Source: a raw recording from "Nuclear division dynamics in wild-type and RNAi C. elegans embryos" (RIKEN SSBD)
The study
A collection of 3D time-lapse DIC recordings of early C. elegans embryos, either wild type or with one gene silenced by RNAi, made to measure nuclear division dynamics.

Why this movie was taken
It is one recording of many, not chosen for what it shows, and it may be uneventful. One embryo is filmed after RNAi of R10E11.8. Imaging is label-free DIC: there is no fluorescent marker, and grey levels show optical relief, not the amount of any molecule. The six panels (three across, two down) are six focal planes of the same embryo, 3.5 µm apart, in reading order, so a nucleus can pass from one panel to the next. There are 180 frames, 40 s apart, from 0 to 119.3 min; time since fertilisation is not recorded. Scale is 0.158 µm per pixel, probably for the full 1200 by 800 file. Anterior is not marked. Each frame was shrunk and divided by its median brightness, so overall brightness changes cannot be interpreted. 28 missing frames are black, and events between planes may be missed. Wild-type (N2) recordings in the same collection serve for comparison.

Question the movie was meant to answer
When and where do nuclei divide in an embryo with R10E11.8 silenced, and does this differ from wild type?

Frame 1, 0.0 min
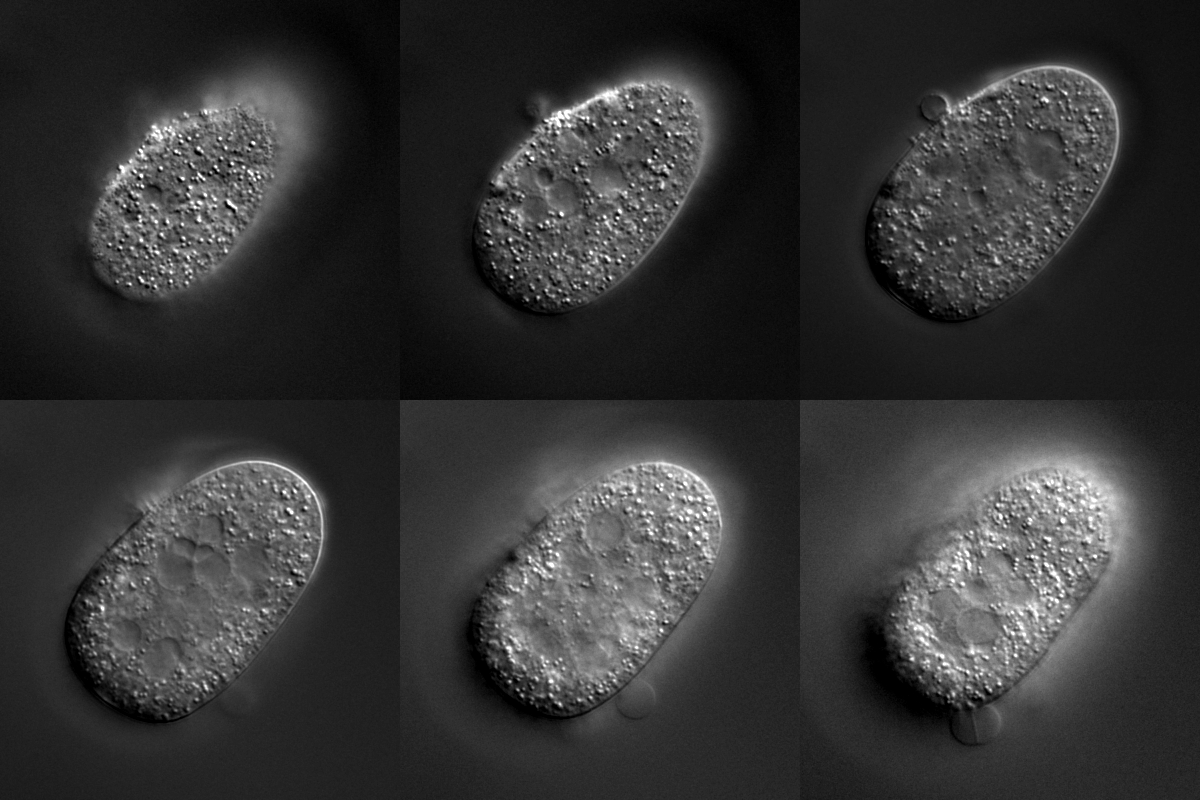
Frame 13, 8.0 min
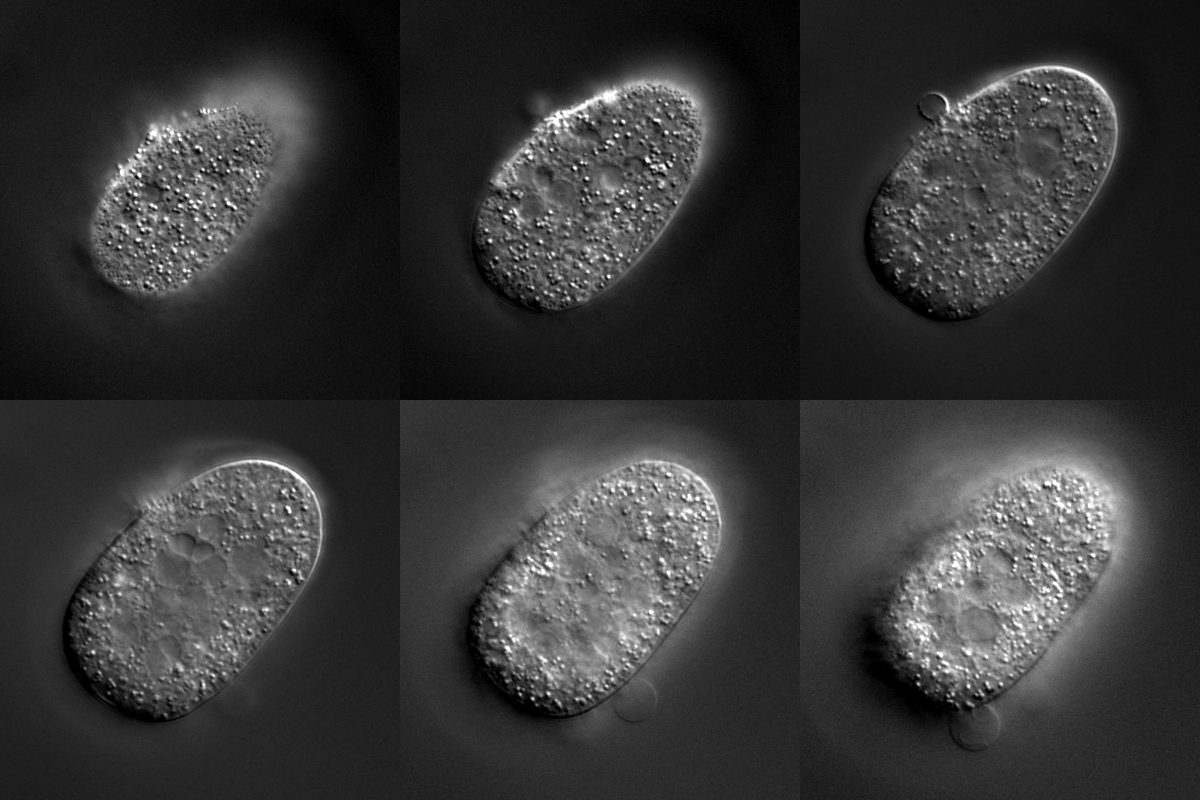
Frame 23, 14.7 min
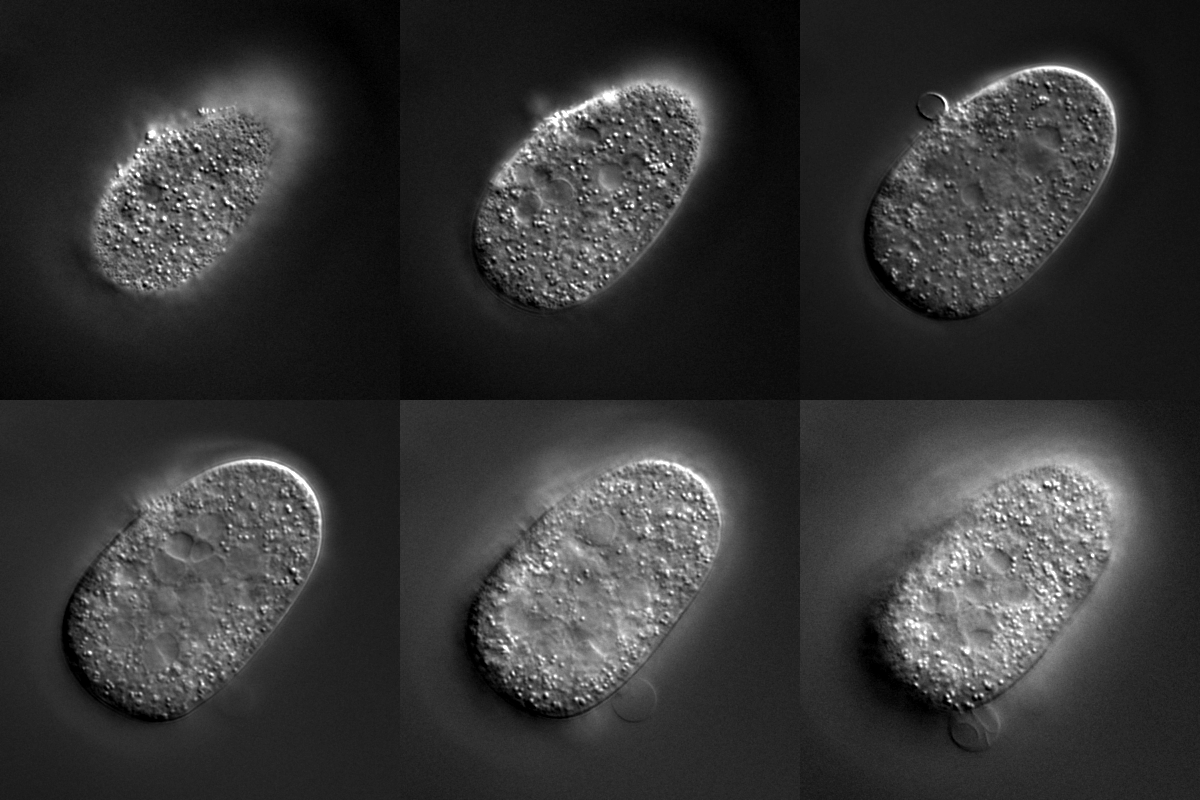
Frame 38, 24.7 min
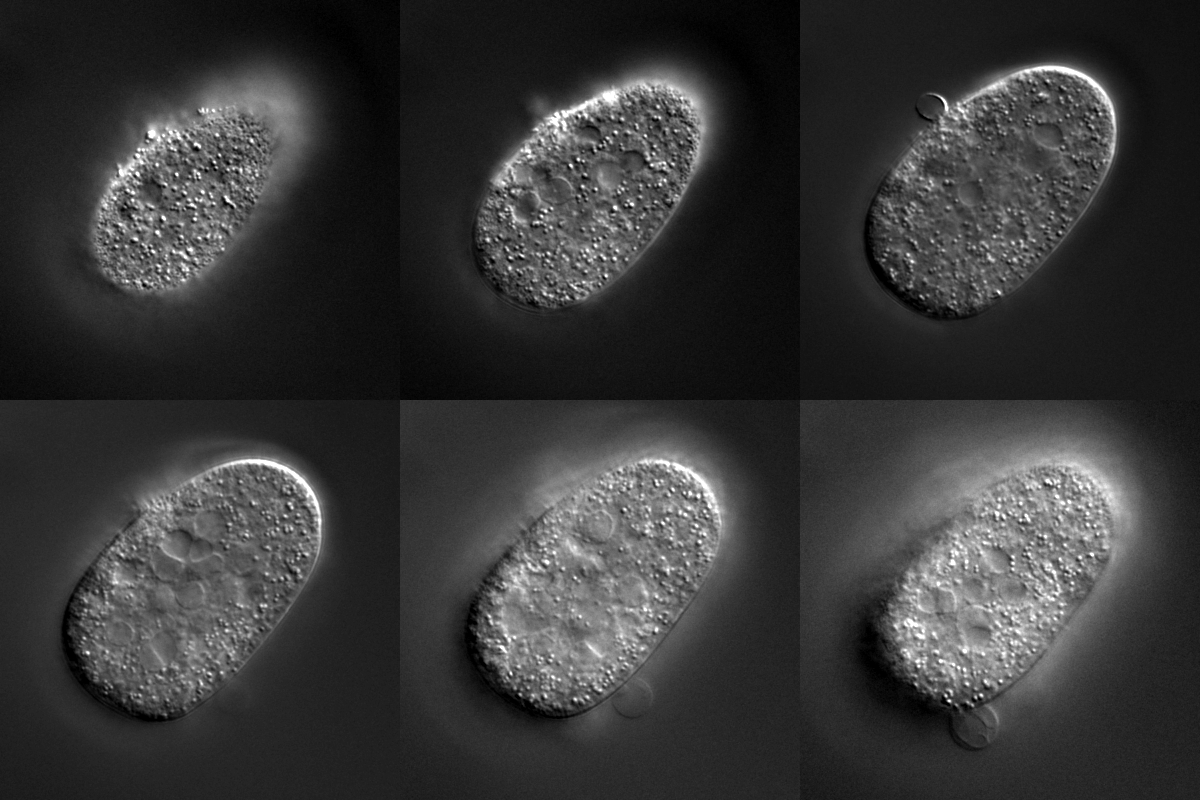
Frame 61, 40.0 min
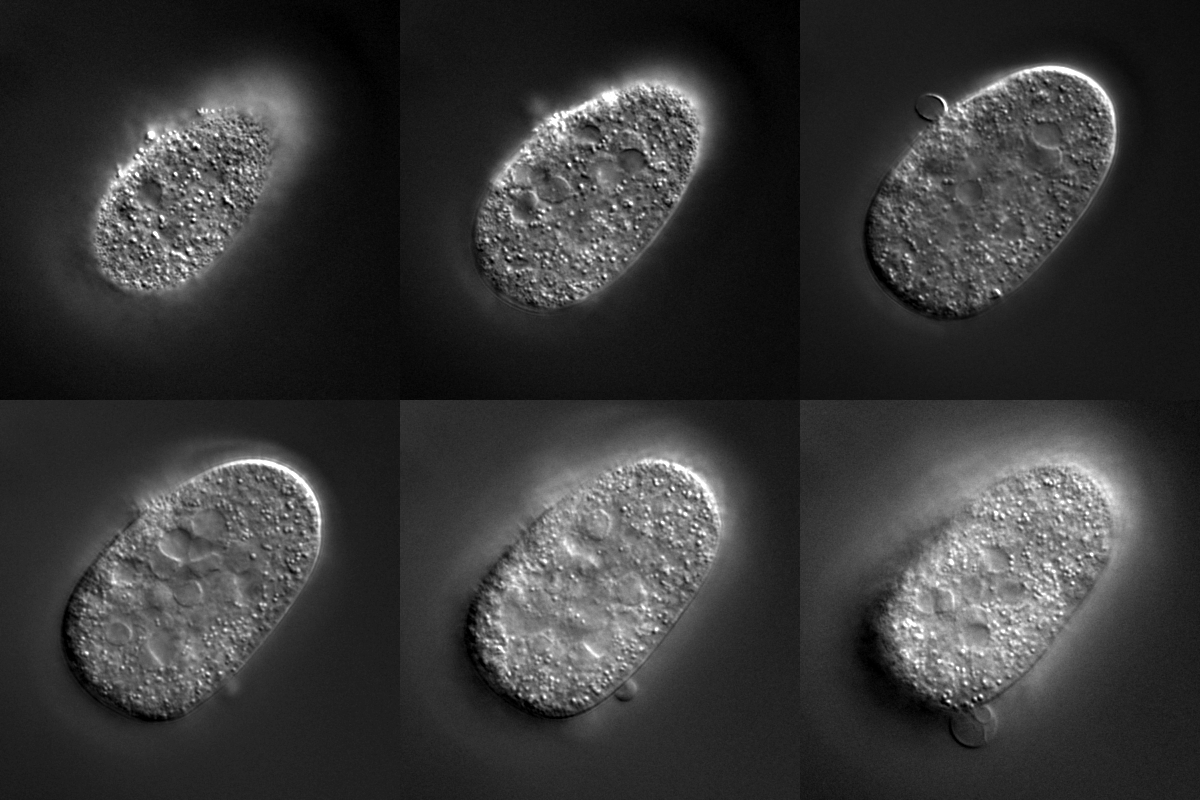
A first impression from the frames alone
A nucleus-like disc passes through optical invisibility, then returns denser and smaller. At 0 min the disc is a faint, watery compartment. By about 8 min it almost loses its relief while neighbouring granules stay sharp. From about 15-25 min it returns with reversed relief, and it then sharpens and shrinks from roughly 6 to 4 µm, staying in place throughout. A continuous rise in refractive index through that of the cytoplasm explains the sequence better than envelope breakdown and re-formation, since there is no spindle and no daughter pair. If the volume follows the cube of the diameter, going from 6 to 4 µm would remove about 70% of it, a large loss if solids are retained. A nucleus losing water or compacting its chromatin during energy failure is a guess. The case also warns that DIC division scoring could mistake such index matching for nuclear envelope breakdown.

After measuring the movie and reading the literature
Two nucleus-like discs turn optically denser, one shrinks
In one worm embryo that does not divide after R10E11.8 RNAi, 2 of 16 clear round bodies measured change from optically lighter than the cytoplasm to denser, passing through a stage of almost no contrast in place, and the better measured one gets smaller; whether they are nuclei is untested.

What is missing comes first. There is no nuclear marker, no fine z-series, no phase measurement and no second R10E11.8 embryo, so identity, true volume, absolute density and any link to the gene are untested. And the change is not general: of 16 clear bodies measured, only 2 go from clearly negative to clearly positive relief; two more end positive from an unreadable start, six end near zero, and others stay as they were.

The embryo does not cleave. It is an unfurrowed mass of clear round bodies, and its granules freeze during the movie (frame-to-frame correlation 0.93 to above 0.99). The four wild-type movies opened cleave normally by eye.

The named disc in plane 5 does what the first reader described. It starts with the relief sign of a wild-type nucleus, lower in refractive index than its surroundings. Signed rim contrast goes from -0.25 through zero once, at about 4 min rather than 8, to +0.48, following one exponential after 8 min (tau 24 min). Disc-free places change by -0.01 +/- 0.07. A thin rim remains visible. A second disc in plane 4 crosses at about 17 min, less smoothly.

Focus is an unlikely cause but not excluded. Granules keep their polarity, and at frame 1 no plane next to either disc shows positive relief. Against this, plane 5 at the second disc's position is still negative when plane 4 is positive, and only 3 of 7 hand-placed wild-type nuclei gave a clean negative sign through nearly all planes. Median scaling of frames cannot reverse one disc and spare the granules.

The first disc's fitted diameter falls from about 5.8 to 4.2 µm. The cube law gives 61-65% loss, but only about 40% over the period when the fit is secure, and depth motion could contribute. One vacuole-like body grows and stays low in index; the granule field hardly changes area. Condensation of the first disc fits best. Dilution of cytoplasm could help, since five bodies drift from clearly negative to near zero.

The nearest paper opened, PMC12356907, shows that nuclei are lighter than cytoplasm, also in worm embryos, and that this inverts in senescent human cells. What is left as new, if the discs are nuclei, is a filmed crossing in a worm embryo. The search was cut short, and similar phases may be described for worm cell death. The practical point is modest: loss of relief in DIC is not, alone, proof that an envelope broke down.

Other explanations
1. Focus or z-motion of a fixed object, about 8%: against, granule polarity fixed, different crossing times, no positive neighbour plane at frame 1. For: B's neighbouring plane 5 is still negative at frame 84, drift is about 3 px early. Z-motion could also account for part of A's shrinkage. The wild-type focus control is only partial: 3 of 7 hand-placed nuclei (other3 frame 20, 1; frame 40, 2) are negative in nearly all planes, and 4 of 7 give mixed signs or near zero, up to +0.41, perhaps from poor centring or cell edges.
2. Envelope breakdown and re-formation, about 4%: against, same place, no daughters, rim persists; wild-type breakdown looks different by eye.
3. Different objects early and late, about 5%: against, continuous kymograph edges for A; not tested by kymograph for B.
4. Vacuoles or other clear bodies, about 40% on identity and compatible with the reversal: for, at least 16 clear bodies in one unfurrowed mass, only 2 of which clearly reverse; against, the clearest vacuole-like body V1 moves the opposite way.
5. Dilution or darkening of the surroundings alone, about 10%: for, five bodies drift from negative to near zero, as a falling cytoplasmic index would give; against, it does not explain A's shrinkage or K and V1 staying negative.
6. Osmotic shift in a leaky embryo against energy failure, as cause: undecided.

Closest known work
Nearest, opened in passages: PMC12356907. Nuclei are less dense than cytoplasm in many eukaryotes including C. elegans embryos, set by a pressure balance; the ratio inverts in senescent human cells as cytoplasm dilutes. Same: inversion of nuclear and cytoplasmic density. Differs: cell type, cause, direct density measurement there. Left as new, only if the discs are nuclei: the crossing filmed over time in a worm embryo.
PMC3591282 (opened, passages): refractile button-like cell corpses under Nomarski, chromatin condensed. Differs: whole corpse, later stage. That worm cell-death descriptions include a phase where nuclear and cytoplasmic refractivity match is recalled, not tested; the review tried was unavailable. If so, less is new.
PMC1343549 (opened, passages): chromatin condenses at the envelope in anoxic worm embryos; no index or shrinkage in the passages.
PMC3694102 (opened, passages): ATP depletion compacts chromatin in HeLa cells.
PMC1635065 (opened, passages): eggshell-defective embryos are osmotically sensitive and can be multinucleate; different genes.
PMC3173474 (opened, search terms only): permeable embryos; no V-ATPase passage found.
PMC1175842 (abstract in search only, not opened): automatic detection of nuclei in DIC.

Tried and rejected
Optimised best-circle search: null 95th percentile 0.35, erratic signs in wild type; used only for radii, and disc C was dropped. V2 tracking failed. Claim that discs in general reverse: not upheld, 2 of 16. My earlier description of a growing low-index body over A in plane 4 (G): measured -0.22 to +0.03, so 'low-index' is withdrawn. Whole-embryo contraction: not found.
Processing: each frame is divided by its median, which rescales brightness but cannot reverse signed relief in one disc while granules keep polarity. Missing frames are black; the only gap at A's crossing is frame 7. Planes are single sections, not projections; averaging was only +/-1 px in centre and radius. Excerpting in z (3.5 µm) could affect apparent diameter.
Last literature query was refused and an earlier one on refractivity found nothing relevant: the literature check is incomplete.

